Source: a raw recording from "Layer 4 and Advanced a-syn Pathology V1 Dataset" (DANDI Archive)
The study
Alpha-synuclein preformed fibrils, which seed Lewy-like aggregates, were injected into mouse primary visual cortex (V1), and neuronal calcium was later imaged there in living mice, in layer 4 at 3-6 months and at an advanced stage from 11 months.

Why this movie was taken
It is one of many runs collected to follow neuronal activity; nobody chose it for what it shows. It is a spontaneous activity run in Thy1-jRGECO1a mouse 1232, 11 months after injection; the file does not say whether fibrils or control. Two-photon imaging of jRGECO1a, a red calcium indicator in excitatory neurons that brightens when they fire; it does not label aggregates. Left: fluorescence, fixed contrast. Right: the same field as rise above each pixel's 30th percentile in this clip, black 0% to white +52%; fine speckle is noise, embossed edges are tissue motion. The clip is 59.6 s, 150 frames, about 0.4 s apart, each averaging 4 raw frames (10 per second), taken from raw frames 1998-2597 of 3000. Frames were rigidly aligned and smoothed in time and space, so brief events are blurred. No scale; the picture may be rotated or mirrored.

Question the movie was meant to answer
What spontaneous calcium activity, if any, occurs in this field, where and when?

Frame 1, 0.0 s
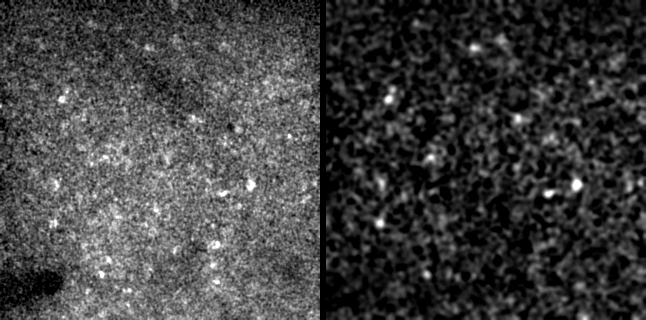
This is a patch of mouse primary visual cortex in which excitatory neurons carry jRGECO1a. When such a neuron fires, calcium enters through voltage-gated channels and binds the indicator, which brightens quickly and fades as pumps clear the calcium. In other work the signal fell by half about 0.4 s after a visual response with virally expressed jRGECO1a [PMC4846379] and in only 0.11-0.18 s in Thy1-jRGECO1a mice [PMC6181368], so each flash reports a spike or burst and anything longer implies continued firing or smoothing. The cells sit among labelled processes that give the diffuse background, and the unlabelled dark band and dark patch are probably blood vessels or their shadows. With no stimulus set, activity should come from recurrent cortical and thalamic input and the animal's state. The study asks whether seeded alpha-synuclein aggregates alter such activity, but this mouse's treatment is unknown and aggregates are invisible here.

At the start, the network is sparsely active: roughly eight to ten scattered small spots stand above their own baselines, while most of the field stays at noise level. Two neighbouring spots are strongest, a compact, probably somatic one and a smaller elongated one that could be a partly sectioned cell or a process. Several other bright cells, including a cluster farther from the vessel band, show little rise, so their brightness is mostly resting signal. Whether the active cells began together, or are already decaying, cannot be told from one frame.

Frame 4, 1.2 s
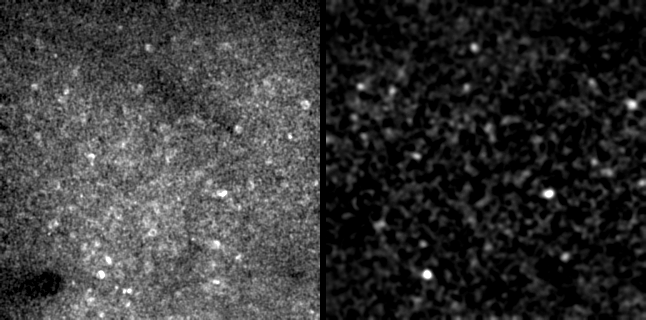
The network stays sparsely active, but its active membership turns over within a second: neurons rise and fall on separate schedules rather than in one population burst. The compact cell that was strongest at the start had dimmed by 0.4 s and was lost in the noise by 0.8 s, which is compatible with firing that has stopped and calcium being cleared. A cell beside the vessel band faded similarly. The brain settling slightly in depth could also remove cells in this way, and these few frames cannot exclude it.

Meanwhile a neuron near the field's edge switched on by 0.4 s, and one in the cluster near the dark patch climbed from a faint rise to a strong one; both remain elevated. Another cell on that side peaked at 0.4-0.8 s, then fell. The elongated neighbour of the faded cell stays bright and now looks rounder, so it is more likely a soma. Its persistence could mean repeated spikes, or simply that it remains in focus while its neighbour leaves. Onsets are scattered, with no sign of a travelling wave, so if these are firing events they are probably driven by separate local inputs.

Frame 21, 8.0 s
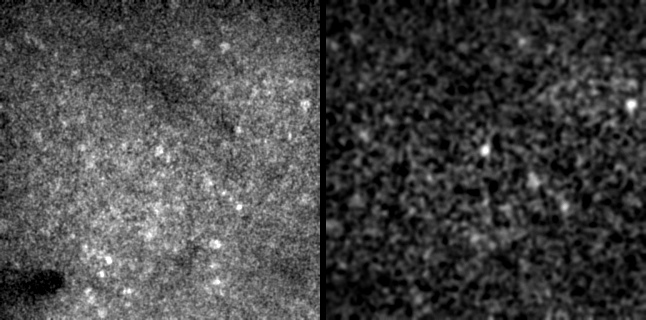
The network runs down to a near-silent lull and then partly re-engages, with one neuron firing in two separate bouts. The elongated cell that was strongest at 1.2 s is back in the noise by 2.4 s. The active neuron near the dark patch is still raised then, but gone by 3.6 s, when a previously faint neuron between the vessel band and that patch flashes briefly. By 5.6 s no cell stands clearly above baseline.

The edge neuron fades through 3.6 s, is quiet at 4.8-5.6 s, then is strongly active again at 6.8 and 8.0 s, so it received renewed drive rather than clearing calcium slowly. A central neuron with a weak rise at 4.8 s now flares, alongside two weaker cells.

The background between cells also rises now, most around the edge neuron. This may be shared activity in axons and dendrites, perhaps from a change in arousal, but a small focus shift could look similar.

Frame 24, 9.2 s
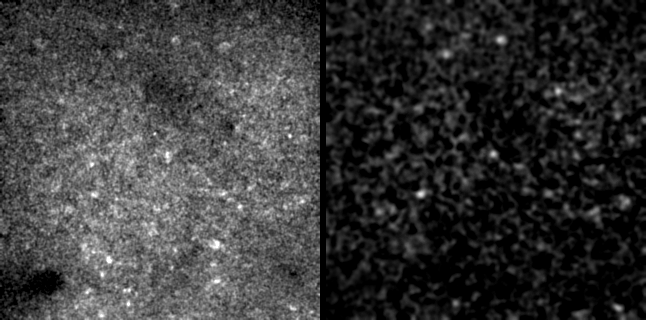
The active set is replaced almost completely in about a second, but probably much of this is the brain moving along the optical axis rather than neurons taking turns to fire. The pattern of resting cell bodies itself changes between 8.0 and 8.8 s: a string of small puncta, perhaps a beaded axon or a dendrite, emerges across the middle, and the dark patch shrinks and softens. One of the brightest of these spots lies where the elongated cell stood at 1.2 s, so that cell may have returned to focus. Bright cells near the dark patch mostly persist, so the shift is probably small.

The edge neuron falls from strong at 8.0 s to weaker at 8.4 s and is lost by 8.8-9.2 s, and its cell body leaves the fluorescence image too. Indicator decay alone could be this fast, since half-decay is 0.11-0.18 s in Thy1-jRGECO1a lines [PMC6181368], so the end of firing and defocus cannot be separated. Its second bout began by 6.8 s while the resting cells were steady, so that onset was probably real firing. The central neuron also dims stepwise over 8.4-8.8 s.

Spots in the punctate string peak at 8.4-8.8 s and fade, and new ones show near the field's top by 9.2 s; firing cannot be separated from entry into focus. The background falls by 9.2 s, so part of the earlier rise was probably motion.

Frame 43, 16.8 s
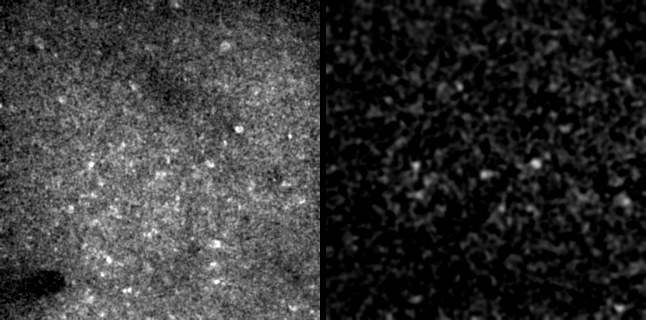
The network settles into sparse firing with repeat participants, while the brain probably rests at a slightly different depth from the first 8 s. The punctate string fades and the background is low by 10.4 s, but the resting cell bodies keep the pattern they took on after the shift rather than regaining the earlier one. The compact cell at the end of the vessel band is visible again by 10.4 s and brighter than before the shift, so its return does not show that the old depth is restored.

A central neuron is up at 10.4 s, weaker at 11.6 s, raised again at 12.8 s, strongest at 14.8-15.2 s and fading by 16.8 s, so it probably fires in repeated bouts. Its close neighbour is raised with it until about 13 s but not later, so the two may share some input without being locked together. Another neuron flares at 13.6-14.4 s, while one far to the side stays raised from 10.0 to about 13.6 s, then declines.

The busiest moment is 14.8-15.6 s, when about six scattered neurons are raised together, most of them between the vessel band and the dark patch, while the resting cells hold still. This is probably firing in a handful of cells, with or without shared input; independent bouts could overlap this much by chance. By 16.8 s a previously quiet neuron leads.

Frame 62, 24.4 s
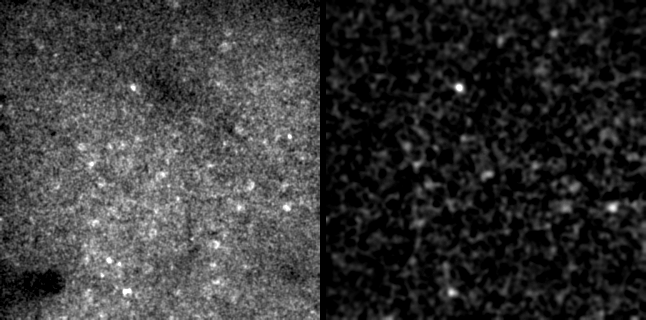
The network alternates between scattered firing and a brief moment of shared activity. At 18.0 s a central neuron flares, then is lost by 19.2 s as a small group near the edge beyond the vessel band takes over. One edge cell had already been raised since 16.8 s. The resting image also departs briefly from its usual pattern at 19.2-19.6 s, so part of this edge group may be entering focus.

At 22.0 s six or seven neurons are raised together, most between the vessel band and the dark patch, and the central neuron has re-engaged. Some were already up at 20.8 s, so recruitment was gradual. Four of them, including the central neuron, were also raised together at 15.2 s. The resting cells hold still at both times, so this is probably firing rather than focus, and the four could share recurrent or arousal-linked input, although overlap of independent bouts is not excluded. By 23.2 s nearly all are at or near baseline.

The cell beside the vessel band, raised at 22.0 s and nearly silent at 23.2-23.6 s, is strongest at 24.4 s, which suggests renewed firing. A cell near the edge also flares for under a second around 24.4 s. The compact cell at the band's end is dim at 23.6-24.0 s, but the other resting cells have not changed, so its dimming is weak evidence of a depth shift.

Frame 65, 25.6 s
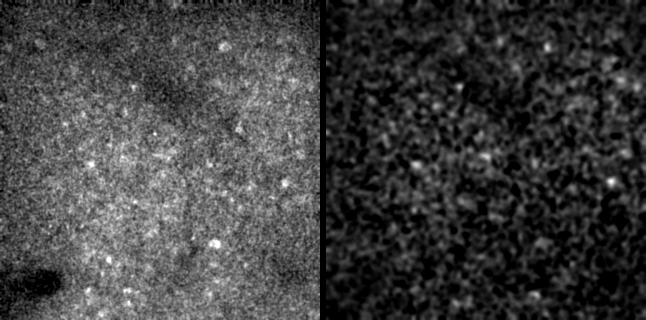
The firing group from 24.4 s dies away while the focal plane probably shifts again. The cell beside the vessel band stays strong at 24.8 s, weakens at 25.2 s and is only faint at 25.6 s. It holds its place, and its gradual fall over about a second fits calcium being pumped out after the renewed firing suggested earlier, though defocus may add to it.

The bright cell near the edge drops sooner, mostly by 24.8 s, and a separate neighbour emerges at 25.2 s and leads at 25.6 s. The first also leaves the fluorescence image, as do several cells around it, while others sharpen. This exchange looks more like tissue moving in depth than one neuron handing activity to another, but the newcomer may also be firing.

By 25.6 s the background between cells rises modestly, as it did near 8 s. Shared activity in axons and dendrites is possible, but motion explains the simultaneous cell turnover better. No population burst appears.

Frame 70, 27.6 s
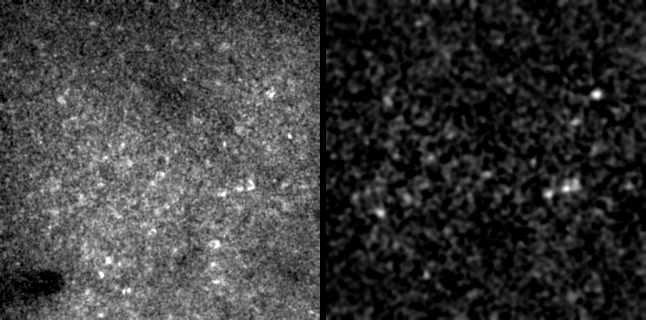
The active set turns over again, but probably as a mixture of firing and continued movement of the brain in depth. The edge neuron that led at 25.6 s holds through 26.0 s, is only faint at 26.4 s and is then lost. In that same step two small neighbouring spots appear nearer the centre. This exchange again fits a focus shift, especially as the background peaks around 26.0-26.4 s and falls afterward, much as it did near 8-9 s.

Later onsets are staggered. The brighter of the pair stays strong through 27.2 s, then dims slightly as a third spot joins beside it, forming a short row. The two outer spots of the row stand where the pair of strongest cells stood at 0.0 s, and one of them also showed at 8.4-8.8 s, so they are probably the same somata coming back into focus rather than one beaded process. A cell beyond the vessel band rises at 27.2 s and leads at 27.6 s; its ring-like outline suggests a soma with an indicator-free nucleus. It probably fires, but it also newly sharpens in the fluorescence image, so entry into focus may contribute.

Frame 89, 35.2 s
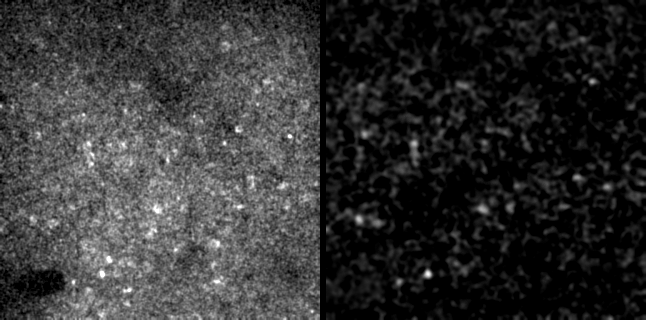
One neuron near the dark patch dominates the network with the longest activation so far, though part of its rise is probably refocusing. It is faint at 27.6 s, strong from 28.0 s, brightest around 30.4 s, and weaker but still raised at 35.2 s. The resting cells change over the same step and by 28.4 s regain the pattern of the first 8 s, so the brain has probably returned to that earlier depth. This cell is a sharper and brighter soma there even at rest, as it was before 8 s. Its two brightest neighbours look the same at both depths, so their steadiness cannot exclude the shift. It still exceeds its own quiet level at this depth for about seven seconds, far longer than one transient, so it probably keeps firing on top of that.

A cell nearer the edge is strong at 28.8 s, weaker at 30.0 s and strong again at 31.2 s, suggesting two bouts. The row of spots and the leader from 27.6 s are gone by 29 s, as expected once the plane has passed them.

A more central cell peaks at 32.8 s. At 33.2-34.0 s several other scattered cells rise within about a second while the resting cells hold still, then mostly subside by 35.2 s. This is firing rather than motion, and it may reflect brief shared drive or chance overlap of separate bouts.

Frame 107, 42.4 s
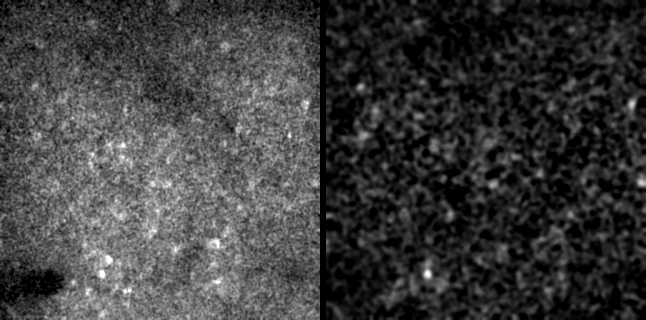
The network stays sparsely active, and one neuron near the dark patch keeps re-engaging. It is strong at 35.2 s, weak at 36.4 s, strong again at 37.6 s, near baseline at 40.0 s, then very bright at 41.2 s and still raised at 42.4 s. Its soma and bright neighbour stay visible throughout, so recurrent bouts of firing explain this better than movement in depth.

Other cells follow different schedules. A central neuron fades at 36.4 s and brightens again at 37.6 s with a diffuse halo, possibly nearby active processes. One cell flashes alone at 36.4 s, and a different neuron near the dark patch rises at 38.8 s. A cell across the field is raised at 40.0-41.2 s, then weakens. Separate inputs probably drive them; no population burst appears.

At 42.4 s the background rises while several small bright cells dim or blur and another appears near the edge, so the focal plane has probably shifted again.

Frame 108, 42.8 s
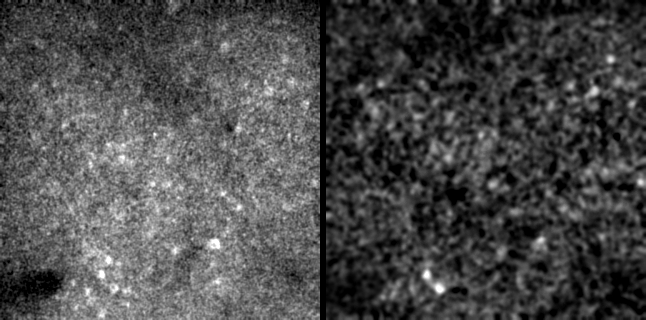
The network's active set changes again within 0.4 s, in a way that fits firing near the dark patch superimposed on continuing movement of the brain in depth. The repeatedly active neuron there stays raised, though slightly dimmer, while a close neighbour goes from little or no rise to the strongest signal in the field. This neighbour probably begins a burst, because other bright cells beside it hold their places. However, it was barely visible in the fluorescence image before, so entry into focus may contribute.

Across the field, beyond the vessel band, one edge cell fades mostly away as two or more other spots appear nearby, while another edge cell stays raised. The background between cells also rises, and several small spots and a dark pit beside the compact cell at the band's end sharpen together. This supports the suspected focal shift at 42.4 s and makes a population burst a weaker explanation.

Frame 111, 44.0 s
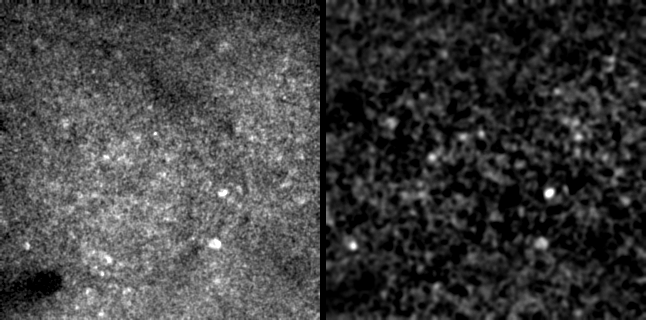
The active set changes again while the brain is still displaced in depth, so most of these gains and losses cannot be assigned to firing. The repeatedly active cell near the dark patch is weaker at 43.2 s and has lost nearly all its rise by 43.6 s, and its soma dims to below its usual resting brightness, which means that it is leaving focus as well as perhaps falling silent. Its neighbour stays strong at 43.2 s, weakens at 43.6 s and is mostly gone by 44.0 s. That short course fits a brief burst followed by calcium clearance, and the ring-like outline at 43.2 s suggests a soma. Other cells in the cluster also dim.

A neuron nearer the centre becomes strongly raised at 43.2 s and leads by 44.0 s. It is the same soma that was strong at 0.0-1.2 s and stood out during the suspected shifts at 8.4-8.8 s and 26.4-28.0 s. Its repeated return whenever the resting image changes makes entry into focus at least as likely as firing, although movement-linked firing is not excluded. A cell beyond the dark patch appears at 43.2 s, peaks at 43.6 s and slightly weakens; it did not appear at the earlier shifts, so firing is more plausible there. The large bright soma also stays raised throughout, as it was at 8.4 and 26 s, which again fits a cell nearer the displaced plane.

The compact cell at the vessel band's end is lost after 43.2 s as the background falls.

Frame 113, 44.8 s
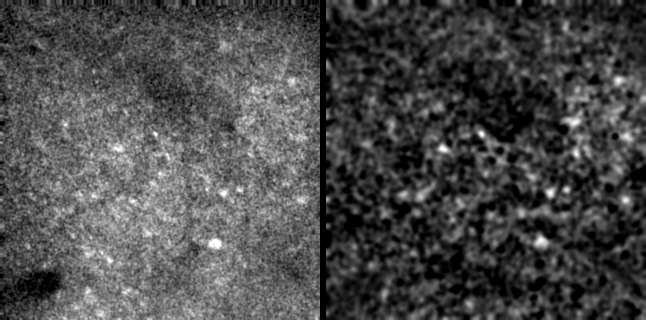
The brain probably moves further in depth, so most of this turnover is better explained by tissue movement than by a population burst. Background between cells rises first beyond the vessel band at 44.4 s, then across much of the field by 44.8 s, peppered with small dark pits, while the vessel band deepens and the cluster near the dark patch blurs. Shared activity in axons and dendrites could raise the background but would not by itself produce the pits or blur the cluster.

The neuron that led at 44.0 s stays strong at 44.4 s and dims only modestly by 44.8 s, as expected if it lies close to the displaced plane. The cell beside the dark patch falls by nearly half by 44.4 s and sinks into the raised background, and its soma fades too; indicator decay and loss of focus could each do this. Several spots stand out at 44.8 s, one nearer the centre, but firing cannot be separated from entry into focus. The large soma holds its place and is strongly raised. The resting cells now match their usual pattern less well than at any earlier moment in the clip, so this is probably the largest displacement so far, even though some large cells stay in view.

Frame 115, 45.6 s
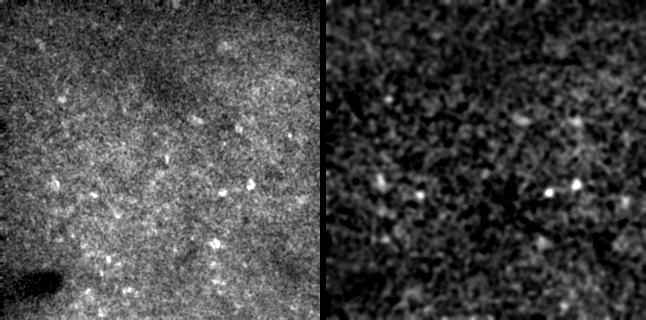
The brain probably begins to move back toward its usual depth, and a few neurons stand out as it passes. Between 45.2 and 45.6 s the background rise drops by about a fifth, cell bodies sharpen near the dark patch, and the compact cell at the vessel band's end reappears with a modest rise. A dark pit marked its place at 44.8 s, so at least some pits are probably resting cells that had left focus.

Two neighbouring neurons beyond the vessel band now lead. One was already raised from 43.2 s onward and brightens in place; the other becomes a compact soma only at 45.6 s, where a faint streak lay before. They are the pair that led at 0.0 s and that came up together at 28.0 s, as the brain finished an earlier shift. They probably lie at a depth crossed on the way back, so refocusing alone could make both exceed their usual baseline. Firing linked to the animal's movement could produce the same timing. Two cells across the field also rise by 45.6 s, with the same ambiguity.

The spot nearer the centre weakens at 45.2 s and is nearly gone by 45.6 s, and the large soma loses about a quarter of its rise by 45.6 s, mostly as expected from refocusing.

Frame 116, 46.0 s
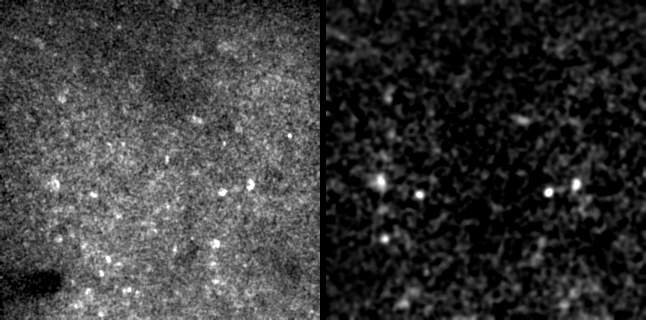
The paired neurons beyond the vessel band stay bright while the background falls and the brain probably passes through the last step back to its usual depth. Both hold their places: one is as strong as at 45.6 s, while its neighbour is similar, with a more elongated outline. Their persistence does not by itself favour firing, because the resting image now resembles 0.4 and 28.0 s, the other moments when this pair was in view. High calcium and sharp focus therefore both remain possible.

Across the field, one of the two cells that rose at 45.6 s strengthens and the other stays high. The first was also raised at 0.0 s and weakly at 28 s, so it may belong to the same depth. Another, nearer the dark patch, goes from faint to clearly raised and newly sharpens in the fluorescence image along with a few other small spots, so entry into focus may contribute to its onset.

A cell nearer the vessel band loses most of its rise as its soma fades from the fluorescence image, which favours defocus at least in part. With only about five strong cells, this is sparse coactivity at most, not a population burst.

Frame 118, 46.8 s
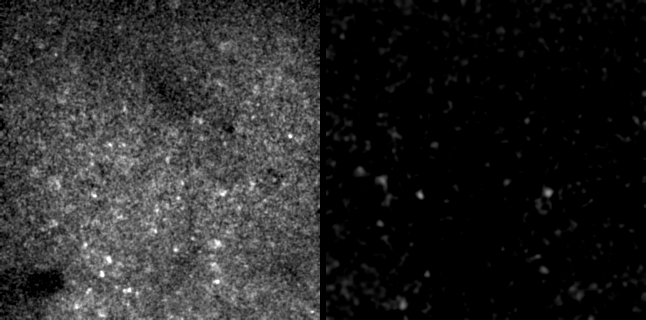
The active cells fade within 0.8 s as the brain settles back to its usual depth, and the whole field then grows dimmer, so the near-blank activity picture at 46.8 s overstates how silent the network is. Background and resting cell bodies everywhere, including around the vessel band, are already about 8% below their usual brightness, and they had stood about 9% above it at 45.2 s. Focus is not the obvious cause, because the resting cells have regained their usual pattern. A fall in shared calcium signal between cells, absorption by extra blood after a bout of movement, or a change in the light reaching the detector could each contribute, and the movie cannot separate them.

The pair beyond the vessel band separates: by 46.4 s the outer neuron has lost more than half its rise, and its soma shrinks in the fluorescence image. Its partner stays strong at 46.4 s, then is only modestly raised by 46.8 s. Both falls fit the plane moving off these somata, with calcium clearance possibly adding to it. Across the field, one active cell likewise holds until 46.4 s before fading, while its companions weaken sooner.

Dark pits sharpen beyond the band and the compact cell at its end is dim. A faint ring beside the surviving neuron may be another soma; its weak rise is not convincing firing.

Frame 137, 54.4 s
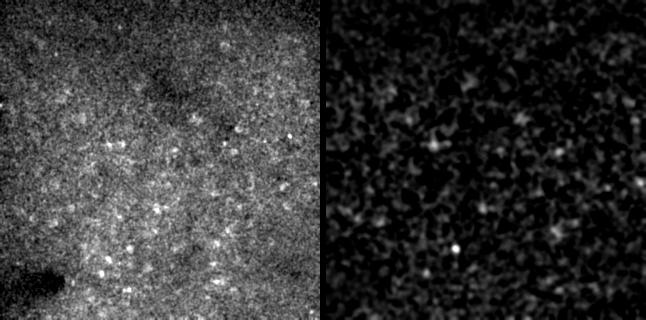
The network passes through a quiet spell and then re-engages at staggered times. The field keeps dimming to about 12% below its usual brightness at 47.6 s and recovers by about 49 s. Background and resting somata dim in nearly the same proportion with their pattern unchanged, so the blackness at 47-48 s is mainly a field-wide loss of light rather than silence or a change of focus. Even judged against their own surroundings, no cells stand out clearly from 47.2 to about 49 s, so firing is probably low, but no lower than in earlier lulls. Only weak spots appear through 50.4 s.

From 51.6 s, with the resting cells steady, neurons fire in quick succession. A soma near the dark patch, one across the field and two central cells are strongly raised at 52.0 s. The first stays in view throughout and fades stepwise through 54.4 s, which favours firing and calcium clearance. One central cell strengthens by 53.2 s as the other subsides. Two close neighbours nearer the dark patch also strengthen then, but only one stays strong at 54.4 s, so they are not locked together. Its rise builds gradually over about two seconds in a steady plane, so it probably reflects sustained firing.

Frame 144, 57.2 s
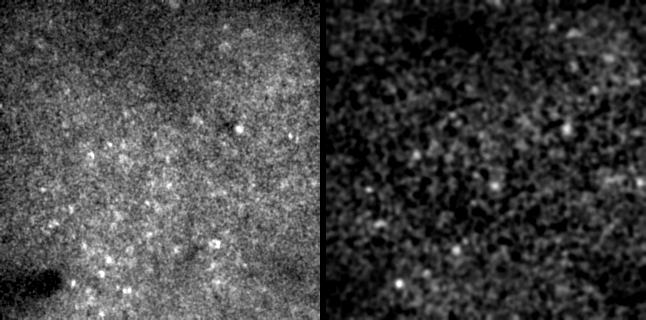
Neurons fire in short, staggered bouts, and then the brain probably begins another shift in depth. The soma beside the vessel band climbs from a weak rise at 54.4 s to a peak at 55.2 s and is nearly back to baseline by 56.0 s without leaving the fluorescence image, which fits a burst followed by calcium clearance. Two cells on the far side of the field rise with it, and a third near the dark patch is strong at 55.2 s, so this is brief coactivity among a few neurons while the resting cells hold still.

The cell that led near the dark patch at 54.4 s weakens by 55.2-56.0 s, then is strong again at 56.8 s, which supports recurrent firing.

The compact cell at the band's end, beside the small dark pit, brightens from 56.4 s and is strongly raised at 57.2 s. Its rise begins before the background does and while the focus is still steady, so it probably fires; until now it has mostly served as a resting landmark. A cell right beside the dark patch also climbs from 56.4 to 57.2 s. By 57.2 s the background rises broadly and another soma sharpens as a ring, so movement may enhance this and other late onsets.

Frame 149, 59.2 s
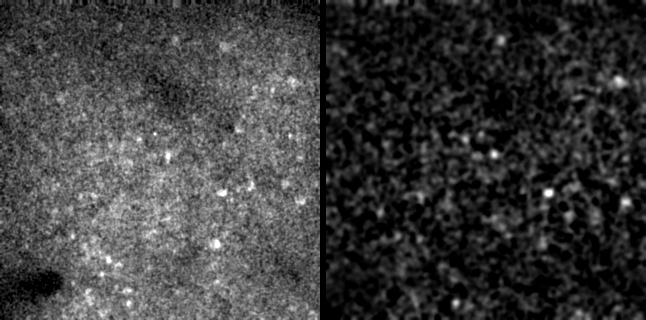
The brain probably completes the depth shift suspected at 57.2 s, and most of the cells that now stand out do so because they come into focus. By 57.6 s three neighbouring spots near the edge beyond the vessel band rise together as the background peaks, and a fourth leads there by 58.4 s. The innermost is lost by 58.4 s and the others fade, while the latecomer stays strong through 58.8 s and weakens by 59.2 s. The same three spots appeared together at 42.8-43.2 s as the brain left its usual depth, and they are hardly visible between shifts, so refocusing is a better explanation than a shared burst. The vessel band also deepens, and the compact cell at its end loses its rise and fades.

The soma between the band's end and the large ring-like soma becomes strong at 57.6 s and is still high at 59.2 s. It outlasts the background rise, but it has behaved this way at every suspected shift, near 8.4, 26.4-28 and 43-46 s, and is faint in between. Its long rise therefore probably follows the position of the plane rather than sustained firing. The large soma brightens with it, as before.

Two central cells brighten at 59.2 s as the background quiets. There is no field-wide burst.

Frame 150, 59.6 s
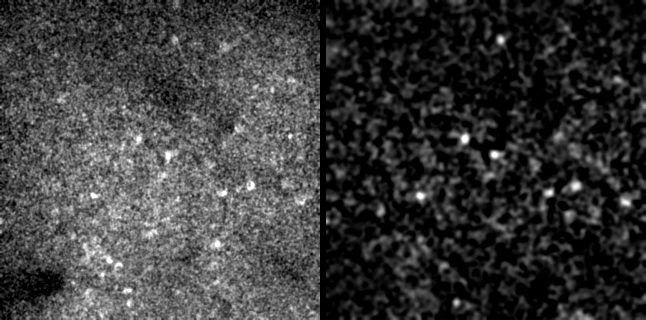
The clip ends with a few cells changing places within 0.4 s as the brain is probably still moving in depth. The soma between the band's end and the large soma weakens as its close neighbour goes from faint to strong and shows as a ring; this is the pair seen at 0.0, 28.0 and 46.0 s, each time at the edge of a suspected shift, so refocusing is again likely. The edge latecomer beyond the band loses more of its rise.

One central cell that was up at 59.2 s holds, and a newcomer nearer the dark patch and a cell at the far edge are also raised. These three were in view together just after the shift at 9 s and faint at the other depth, so the brain may be reaching that level again. A second central soma brightens strongly and did so at neither of those times to this extent, so it is the better candidate for firing.

Across the clip, spontaneous activity is sparse and staggered; whether fibrils shaped it cannot be judged here.

